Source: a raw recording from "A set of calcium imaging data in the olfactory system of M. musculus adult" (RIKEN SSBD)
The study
In vivo two-photon GCaMP imaging at several levels of the adult mouse olfactory system, comparing activity during nasal airflow and during odors at several dilutions. This recording is one of a concentration series that also has other butyric acid dilutions, 'Hex' and blank trials. It was not chosen for what it shows and may be uneventful.

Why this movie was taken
It is the butyric acid 1:300 trial (odor and dilution inferred from the file label) in a living, tracheotomized mouse with artificial sniffing, one cycle per 0.6 s (inferred). GCaMP3 is in mitral/tufted cells, probably their dendrites in glomeruli (inferred). Both panels show the same 509 x 24 µm strip, 0.66 µm per displayed pixel (enlarged 3x). Top: fluorescence in gray, lightly smoothed. Bottom: dF/F against the mean of 48-53 s, blurred by 4 µm: black no change, red +30%, yellow +80%, white +150% or more, blue -25%, cyan -50%. The 207 frames, 0.106 s apart, are each the mean of 3 scans and cover 48.0-69.8 s of a 73 s recording. Stimulus times are not recorded; odor onset at about 55 s is inferred from other trials in the series. There is no motion or bleaching correction, and detector offset is not subtracted, so drift or focus change can look like signal.

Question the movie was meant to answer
Does fluorescence in this strip change around the odor period or with the sniff cycle, and if so where, when and in which direction?

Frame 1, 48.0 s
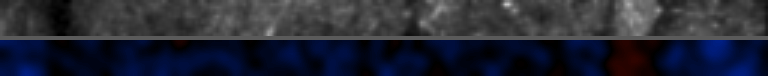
This strip probably crosses several glomeruli of the olfactory bulb, where the apical dendritic tufts of mitral and tufted cells receive glutamate from olfactory sensory axons. Each glomerulus collects axons from sensory neurons expressing one odorant receptor, so neighbouring tufts can respond quite differently to the same odor. GCaMP3 brightens when calcium enters the tufts through synaptic receptors and voltage-gated channels; periglomerular and short-axon cells can inhibit both the sensory terminals and the tufts. Because the mouse breathes through a tracheal tube, the artificial sniff alone sets nasal airflow, which in other work can drive some sensory neurons mechanically even without odor. Butyric acid should later add chemical drive to that rhythm.

At present, before the inferred odor onset, the tufts are near rest. Resting fluorescence shows fine-textured neuropil broken by dark gaps, probably glomerular borders or vessels. One compact, brighter domain between two such gaps, probably a single glomerulus, sits slightly above its own baseline, while much of the remaining neuropil is slightly below. That domain may be at a more active moment of the sniff cycle, or firing spontaneously, but one frame cannot separate these from noise or a small focus shift.

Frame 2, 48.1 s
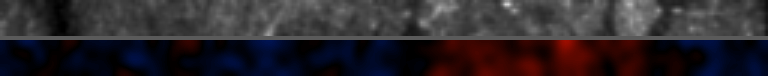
The tufts on one side of a dark gap have probably just taken in calcium together, well before the inferred odor onset. Within about 0.1 s, the neuropil between that gap and the compact bright glomerulus goes from slightly below baseline to modestly above it, mostly under +30%. The stretch spans roughly 110 µm, about the width of one or two glomeruli. Beyond the gap, tufts stay near or just below baseline, as expected if the gap separates glomeruli with different sensory input.

A sniff-driven burst of glutamate from mechanically sensitive axons could recruit the tufts this synchronously, as could spontaneous network firing. The compact glomerulus was already slightly raised one frame earlier and stays so, perhaps because it leads in the same cycle. Fixed bright landmarks argue against a large sideways shift, but local tissue movement in depth remains possible. Recurrence about every 0.6 s would favor the sniff explanation.

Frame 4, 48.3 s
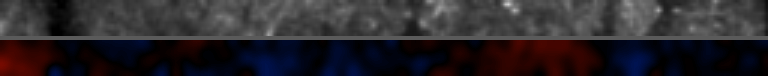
The raised tufts are probably already clearing calcium, while a different group is taking it in. Between the central gap and the compact glomerulus, the neuropil stays elevated for about another 0.1 s and then fades. By 48.3 s the response has shrunk to roughly 80 µm, with the tufts nearest the gap back near baseline. GCaMP3 releases calcium over hundreds of milliseconds in other work, so such a partial fall would fit a brief, weak input that has ended, with pumps and exchangers clearing the residue.

The compact glomerulus falls sooner, reaching baseline at 48.2 s and going slightly below it at 48.3 s, which fits the earlier idea that it leads. Across the far dark gap, the tufts at the opposite end of the strip rise over the same two frames. Glomeruli receiving different receptor inputs could follow one sniff at different phases, but changes this small could also be spontaneous activity, noise or tissue movement; less than one cycle has passed.

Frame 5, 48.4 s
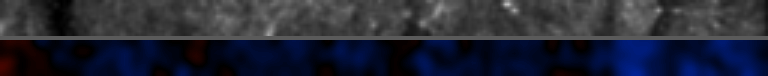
Nearly all the tufts are now at or slightly below their mean fluorescence, so the strip is probably in a trough between inputs. The group between the central gap and the compact glomerulus loses its remaining rise within about 0.1 s. The compact glomerulus drops further, to roughly 10-12% below baseline, and the tufts beyond it dip too. Only those at the opposite end of the strip stay faintly raised, and they are fading as well.

Because baseline is a mean that would include any sniff-driven peaks, a dip below it may be only the low phase of a cycle and need not mean inhibition by periglomerular cells. The fall is quick but possible for GCaMP3, whose decay constant is reported as about 150 ms [PMC4429559], so calcium clearance between brief inputs remains a fair reading. A shift in depth is not excluded, but it would have to spare the tufts around the branching process, which stay a few percent below baseline and hardly change while their neighbours rise and fall. A renewed rise in the same glomeruli near 48.6-48.7 s would favor sniff drive.

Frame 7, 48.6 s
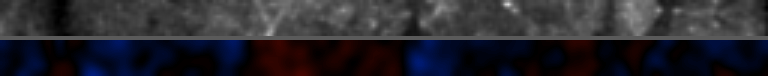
Tufts on the side of the central gap that stayed quiet at 48.1 s now seem to take in a little calcium, while those just across it remain below baseline. The rise begins at 48.5 s as a small patch around a branching process, probably a dendrite, and by 48.6 s spans roughly 100 µm up to the gap, still under +30%. That sharp border fits separate glomeruli with separate inputs. However, both arms of the process also become clearer, so a slight focus shift could contribute.

The compact glomerulus regains baseline, mostly between 48.5 and 48.6 s, about one sniff cycle after its first raised state, which is weakly consistent with sniff drive. The group between it and the gap, which rose at 48.1 s, has not clearly recovered; one cycle later would be about 48.7 s. The opposite end of the strip has lost its faint rise. Sniff locking therefore remains unproven, and noise could still explain changes this small.

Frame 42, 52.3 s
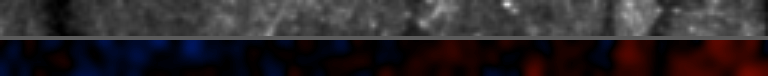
Airflow is probably driving the tufts once per sniff even before odor: most of the strip now cycles at 0.6 s rather than fluctuating at random. Over the latest cycle the neuropil from the central gap to the compact glomerulus and beyond is raised at 51.7-51.8 s. The compact glomerulus dips first, reaching its trough at 52.0 s, followed by its neighbour toward the gap; the opposite end peaks at 51.8-51.9 s. By 52.3 s the compact glomerulus and the tufts beyond it are up again. Over these seconds the compact glomerulus leads its neighbour by about 65 ms and the opposite end lags by about 70 ms, a fixed order that suits mechanically sensitive axons arriving at glomerulus-specific phases. A blank trial of the same strip cycles at the same rate, so the rhythm needs no added odor.

The branching process and its surrounding tufts barely follow it, with swings under 2% against about 12% in the neighbours. Rhythmic tissue movement should have modulated this bright dendrite too, so movement is now the weaker explanation.

One slower event stands apart. At 48.8-49.0 s the whole strip rises together, and tufts between the branching process and the far-gap group stay about 10-20% up until about 50 s before fading. This is probably spontaneous network activity, and nothing lasting follows it.

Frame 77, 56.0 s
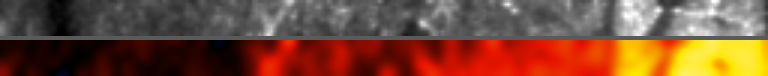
Butyric acid has probably now reached the nose, and its receptors' axons are driving one end of the strip strongly. The compact domain and the tufts beyond it begin to load together at 55.1 s, within one 0.1 s step, and peak near +95% at 55.4 s and +125% at 55.6 s. So large a rise, ending within a few micrometres at the dark border, is hard to explain by focus. In a blank trial the same two domains rise at about the same time, but their brief peaks reach only about +30%, so airflow or residual odor may start a response that butyric acid multiplies.

The two domains rise together and span only about 100 µm, so my "single compact glomerulus" may be part of one glomerulus crossed by a vessel. By 56.0 s both have lost about a quarter of their load, perhaps through adaptation of the sensory neurons or presynaptic inhibition.

Other glomeruli join more weakly. The neighbouring tufts toward the central gap and the third group around the branching process rise from 55.4-55.5 s, ease at 55.7-55.8 s, and reach about +30% and +20% at 56.0 s, probably following successive sniffs. Tufts beside the far gap dip by about 5% during the first large response and recover by 56.0 s; a change that small does not prove inhibition.

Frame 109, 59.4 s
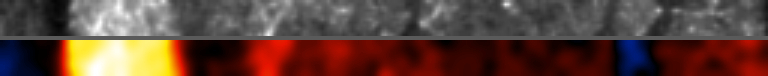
The odor representation has spread and then shifted between glomeruli. Tufts beside the far gap, silent at 56.0 s, begin to load at 56.4-56.5 s and climb stepwise with each sniff to about +125% by 58.4-58.9 s across roughly 70-75 µm, with sharp edges and intact landmarks. This is probably one glomerulus filling with calcium. In weaker butyric acid trials of this strip the same tufts barely respond, so their receptor input is probably less sensitive to butyric acid and needs several sniffs of strong odor.

Two other groups are driven over the same seconds. The branching process and its surroundings pulse from about 56.6 s, the process to +50-70%, and the neighbouring tufts toward the compact domain reach about +40% at 57.3-57.8 s before easing.

The first responders lose their load as the others gain: the tufts beyond the compact domain are back at baseline by 57.4 s and the compact domain by 58.7 s, after which it stays slightly below. Adapted sensory input, or suppression by periglomerular and short-axon cells, could explain this.

Sniff modulation rides on the sustained drive. The late glomerulus peaks at 58.9-59.0 s, eases by 59.2 s and is rising again at 59.4 s, while the branching process peaks about 0.1 s later. Its swings are far larger and earlier in the sniff than its faint pre-odor ones, which movement of a brighter structure would not produce.

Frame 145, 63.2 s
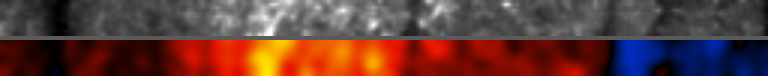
The odor-driven pattern changes abruptly at about 61.2-61.5 s, probably because odor delivery ends. Until then the late glomerulus beside the far gap holds its load at about +75 to +130%, pulsing with each sniff, and the tufts beyond the compact domain pulse again, up to about +30% by 61.3 s. Those far tufts then drop below baseline, and the late glomerulus empties over about 1.5 s, reaching less than +10% by 62.9-63.2 s. A blank and a 'Hex' trial of the same strip also lose their responses near 61.2 s, which supports a common stimulus end.

The third group does the opposite. Already active through the odor, the branching process steps up at 61.3 s and its brightest part peaks near +95% at 62.5-62.6 s, falling only to about +50% at 62.9 s and returning to about +75% at 63.2 s. Loss of inhibition from neighbouring glomeruli, or a true odor-offset response, could add to its drive.

The compact domain has meanwhile sunk to about 15-20% below baseline with its sniff rhythm almost gone, and the tufts beyond it end about 8-10% below. The blank trial shows no such dip, so focus drift is unlikely. Reduced sensory input is the leading cause, because in other work suppressed mitral/tufted calcium is nearly always accompanied by reduced glutamate input [PMC8059884]; local inhibition or afterhyperpolarization remains possible.

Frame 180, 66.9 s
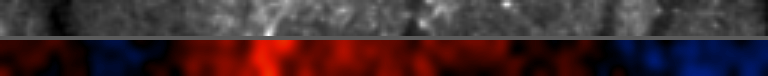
The odor-evoked state is fading, and the compact domain has begun to answer the sniff again. After lying below baseline at 63.2 s with almost no rhythm, it gives a small pulse at 64.8 s, and the pulses grow with successive sniffs to about +20% at 66.5-66.6 s, before it falls back to slightly below baseline by 66.9 s. Returning sensory drive or relief from inhibition could explain this. The tufts beyond it show only weak peaks that just reach baseline, so my suggestion that the two form one glomerulus now looks weaker. Such a local, sharp-edged recovery also argues against movement.

The third group loses its extra drive within about 0.2 s after 64.5 s, then drains more slowly. In the latest cycle the brightest part of the branching process moves between roughly +20% and +55%, lower than at 63.2 s. It peaks at about 66.7 s, after the compact domain, in keeping with glomerulus-specific sniff phases. The tufts between the branching process and the late glomerulus also hold a small sniff-paced rise.

The late glomerulus has slipped a few percent below baseline throughout the cycle. Suppression or afterhyperpolarization after strong firing could do this, although bleaching or slow focus drift could produce a dip this small.

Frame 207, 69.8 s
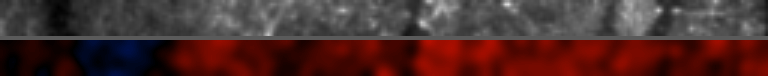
The first responders have escaped their post-odor depression, and the compact domain now answers each sniff more strongly than before odor. Its pulses reach about +37% at 68.4 s; in the last cycle it climbs from baseline at 69.4 s to about +30% at 69.6 s, then halves by 69.8 s. The tufts beyond it, which barely reached baseline at 66.9 s, now cycle from about 7% below at 69.5 s to about +12% at 69.7 s. Restored sensory input, relief from inhibition or rebound excitability could explain this recovery, which makes bleaching an unlikely cause of their earlier dimming.

The compact domain has also moved earlier in the sniff. The neighbouring tufts toward the central gap are still low when it peaks and rise only at 69.7-69.8 s; its lead over them is now about 150 ms, against about 60 ms before odor. The same advance and enlargement follow weaker butyric acid but not a blank trial, so they are probably an aftereffect of the odor on this glomerulus. Movement of the whole field would not advance one glomerulus alone, and GCaMP3's decay constant of about 150 ms [PMC4429559] can accommodate falls this fast.

The third group keeps draining: the brightest part of its branching process reaches about +35-40% at 69.1-69.2 s and is near +10% by 69.8 s. The late glomerulus remains a few percent below baseline, without a clear recovery.

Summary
Mitral/tufted cell tufts in this strip probably sample several glomeruli, each driven by sensory axons of one receptor type and shaped by local inhibition. Before odor most tufts fluctuate by about 12% at the 0.6 s sniff rate, in a fixed order, while those around the branching process hardly take part. At 55.1 s the compact domain and the tufts beyond it load abruptly, peaking near +95% and +125% by 55.4-55.6 s, and are back at baseline by 58.7 and 57.4 s. The neighbouring tufts and the branching process join at 55.4-55.5 s. The late glomerulus starts at 56.4-56.5 s, builds sniff by sniff to about +125%, and holds until about 61.3 s, when odor probably ends; it is nearly empty by 63 s. At that moment the branching process steps up instead, stays high until 64.5 s, then drains. The compact domain sinks 15-20% below baseline, then recovers from 64.8 s with larger pulses, earlier in the sniff, than before odor.

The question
Yes. Calcium rises in every major group during the inferred odor period, with glomerulus-specific onset, size and duration, and falls below baseline afterwards in the first responders. A 0.6 s rhythm runs throughout, clear before odor in most tufts and large in the late glomerulus and branching process during odor. A blank trial has the same pre-odor rhythm and only weak, brief peaks of about +30% in the first responders from 55.2 s, so most of the large changes here go with butyric acid, although airflow or residual odor may add a little. Airflow was not recorded, so sniff locking is inferred from the period. Tissue movement is an unlikely main cause: sideways shifts at the sniff rate are under 0.1 µm, and the bright branching process barely cycles before odor. Stimulus times and movement in depth remain unmeasured.

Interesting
1. Glomeruli differ in sensitivity and timing. The first responders peak as strongly at 1:2700 and 1:8100 as here, while the late glomerulus responds strongly only here. High-affinity input that saturates and adapts, beside low-affinity input that builds over several sniffs, would explain this. I am fairly sure of the difference, less of its cause. Repeats in shuffled order with glutamate or presynaptic calcium imaging would separate sensory input from bulb processing.

2. The compact domain goes from strong loading to suppression, then to larger pulses that lead its neighbours by about 150 ms instead of 60 ms. This recurs in weaker butyric acid trials and not in the blank, so it is unlikely to be focus drift. Reduced sensory drive fits, since suppressed mitral/tufted calcium usually accompanies reduced glutamate input [PMC8059884], but inhibition followed by rebound could contribute. Local GABA receptor block with glutamate imaging would test this.

3. The branching process gains drive just as odor probably ends, while the late glomerulus and the far tufts lose theirs. Release from inhibition by neighbouring glomeruli or an odor-offset input could do this. I am fairly sure of the step but not of its cause. Varying odor duration, with recorded valve times, would show whether the step follows odor end; silencing the late glomerulus would test release from inhibition.

